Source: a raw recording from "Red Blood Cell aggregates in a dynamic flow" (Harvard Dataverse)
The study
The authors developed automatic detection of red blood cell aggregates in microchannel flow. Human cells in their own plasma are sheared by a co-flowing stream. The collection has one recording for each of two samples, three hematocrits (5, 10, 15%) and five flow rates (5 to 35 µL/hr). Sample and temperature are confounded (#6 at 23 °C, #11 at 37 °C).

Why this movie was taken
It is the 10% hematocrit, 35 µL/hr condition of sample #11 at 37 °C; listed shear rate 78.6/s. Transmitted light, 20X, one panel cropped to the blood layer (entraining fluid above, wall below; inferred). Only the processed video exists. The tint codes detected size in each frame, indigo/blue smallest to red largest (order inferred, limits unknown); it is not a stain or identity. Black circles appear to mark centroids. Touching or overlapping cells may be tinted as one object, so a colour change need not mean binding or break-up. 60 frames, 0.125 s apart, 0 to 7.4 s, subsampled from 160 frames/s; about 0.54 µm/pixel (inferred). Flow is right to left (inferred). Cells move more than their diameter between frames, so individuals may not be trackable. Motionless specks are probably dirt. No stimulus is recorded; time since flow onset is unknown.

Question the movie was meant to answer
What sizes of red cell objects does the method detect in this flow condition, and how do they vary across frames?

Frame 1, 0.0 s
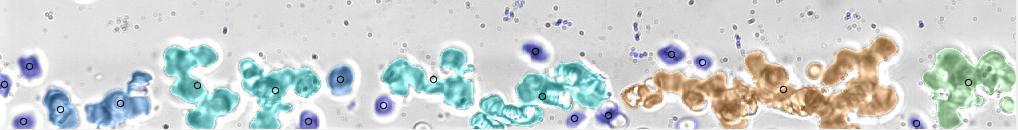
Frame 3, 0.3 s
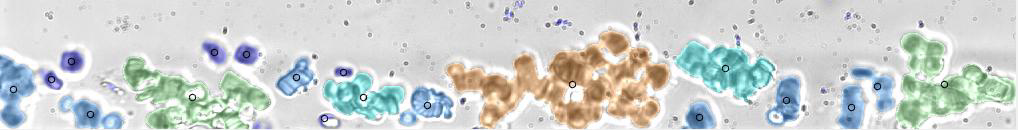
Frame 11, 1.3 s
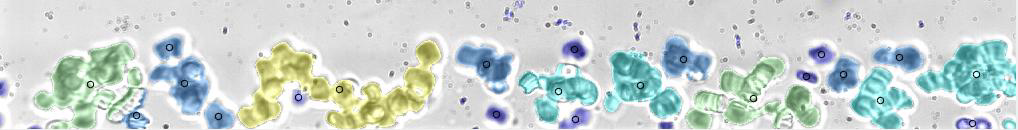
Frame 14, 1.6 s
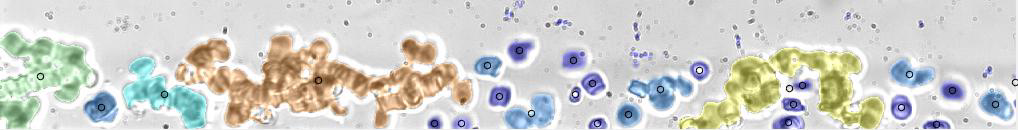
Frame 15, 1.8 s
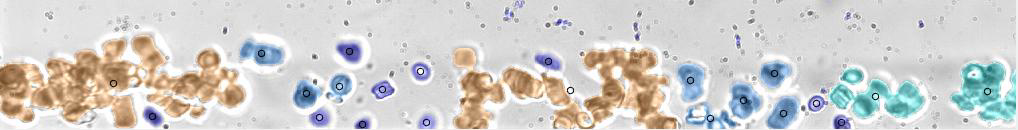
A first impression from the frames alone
Aggregates may experience much less shear than the listed 78.6/s. Seen (from earlier notes): plausible matches give about 0.26 mm/s near the wall, about 0.7 mm/s for cells at the faster edge and up to about 1 mm/s for networks. Across a layer about 40 µm deep this implies roughly 10-30/s. Established: rouleaux survive more easily at low shear. Inference: the coexistence of long rouleaux with a nominal shear above the usual aggregation range may be explained by a local shear several-fold lower. Depth-dependent speed and the inferred scale and frame interval are the main caveats.

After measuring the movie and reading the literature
Blood cells slide past each other slower than labelled
In all five clips opened, the speed of red blood cells rises across the visible layer less steeply than the listed shear rate implies, but near the edge of the picture the shear may match the label in two clips, the third dimension is hidden, and whether this is why the clumps survive is untested.

Do the red cell aggregates in this clip feel the shear rate on its label? This cannot be told. The tests that would decide, a bead profile of the same run, the full-rate recording, the focus depth and a check of the frame interval, could not be run.

What is seen is that cells slide past each other in the image plane less steeply than 78.6/s. Correlating row bands over 59 frame pairs gives 59 px per frame in the lowest band, 118 above it and about 140-227 in mid layer, well above shuffled frames. One lone cell moves 162-171 px in 5 of 5 steps, about 0.64 mm/s. The slope is about 25/s, range 11-39/s. The reader's speeds are thus reproduced, and pixel size drops out of the shear rate; the frame interval does not.

The interior slope is below the listed value in all four other movies, in 236 of 236 frame pairs. Against this, the steeper step from the lowest band to the bottom of the picture, taken as a wall at rest, reaches the listed value in 95 of those pairs, mainly in the two 10% movies. Shear may therefore be concentrated near the wall, with a blunted layer beyond. In the main movie even this step gives only 39/s.

The label comes from beads at mid-depth of a 60 µm channel, averaged over 20 s by another camera. The clip mixes cells at unknown depths, and correlation favours slow ones: injected motion at 78.6/s was barely found, 25/s was. This mismatch is my leading explanation, about 0.4. Evidence for depth is mixed. Speeds within a row spread widely, but cells far from the wall are clearly slower than the layer in only 1 of 4 movies, and the lone cell is similar to the layer in its own frames and faster than 13 of 14 network matches. Flow drifts in the slow movies, but the main movie's wall band is steady in 4 of 4 blocks. A wrong interval or a different meaning of nominal flow, about 0.3, would explain why implied flux is 3-9 fold low in all five.

That long rouleaux persist because shear is low is an untested inference: no break-up was followed, and shear through the depth is invisible.

The nearest opened paper, PMC6053157, plots aggregate size against bead shear without measuring cell motion in the videos. Depth bias (PMC4065105) and pump instability (PMC7231304) are known, and the record itself warns about image speeds. What is new is only the comparison for these five clips of one sample.

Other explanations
(1) Frame interval longer than taken, or nominal flow meaning both streams together: about 0.3. For: implied blood flux is 3-9 fold below nominal in 5 of 5 (1.6 of 5, 2.4 of 7.5, 1.9 of 7.5, 1.06 of 10 µL/hr; main about 5 of 35, hand estimate, full depth assumed). Against a single interval error: shortfalls range from about 2 to 12 fold; 15H_Q10 (listed 11.5) has a lower slope than 10H_Q7.5 (7.98), 0.99 against 2.3, though hematocrit differs too. Consecutive 160 frames/s frames would give about 500/s in the main movie. Intermediate factors not excluded.
(2) Blunted, plug-like layer with shear concentrated near the wall: about 0.2. For: the wall-band secant is far steeper than the interior slope in all four slow movies (10H_Q5 4.9 against 0.7; 10H_Q7.5 10.1 against 2.3; 15H_Q7.5 7.2 against 1.35; 15H_Q10 3.8 against 1.0) and meets the label in 95 of 236 pairs. Against: the crop bottom may not be the wall; in the main movie even this secant is 39/s.
(3) Correlation alone misses fast cells: about 0.1; possible by injection.
(4) False matches: under 0.02; shuffled frames and the lone cell (5 of 5 steps).
(5) Pixel scale: excluded for shear rate, not for mm/s.
Processing: projection over depth and correlation averaging could produce the shortfall, as in (3) and the best explanation; 160-to-8 frames/s excerpting could do so only if the listed interval is wrong; colour overlay and crop cannot create displacement, but the crop leaves the wall position uncertain.

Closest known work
Nearest: PMC6053157 (opened): same device and sample, bead shear against aggregate size; it does not measure cell motion in the videos. Left as new: only the in-plane cell slope of these five clips beside their labels.
PMC4065105 (opened, passages): cell-image velocimetry underestimates mid-plane speed through depth (ratio towards 0.66), and aggregation gives plug-like flow. Same kinds of bias; smaller than the shortfall here, other geometry.
PMC7231304 (opened, passages): syringe-pump flow commonly unstable at small rates; no blood.
PMC5394889, PMC8113559 (abstracts only): simulated aggregation under flow.

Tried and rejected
My first version used the lone cell as evidence of travel near floor or ceiling; compared in the same frames it is only similar to mid layer, so this is withdrawn. It also put flow drift into the explanation of the main movie; steady wall-band blocks do not support this. It gave secants only to mid layer; wall-band secants meet the label in 95 of 236 pairs of the other movies. First script printed nothing. Small-patch tracking in the main movie was mostly chance. Per-frame speeds in the main movie mostly below the null. Blob areas too mixed to settle 0.478 or 0.54 µm/px. The 16 px peak spacing in a check comes from my exclusion window. One guessed PMC id was unavailable.

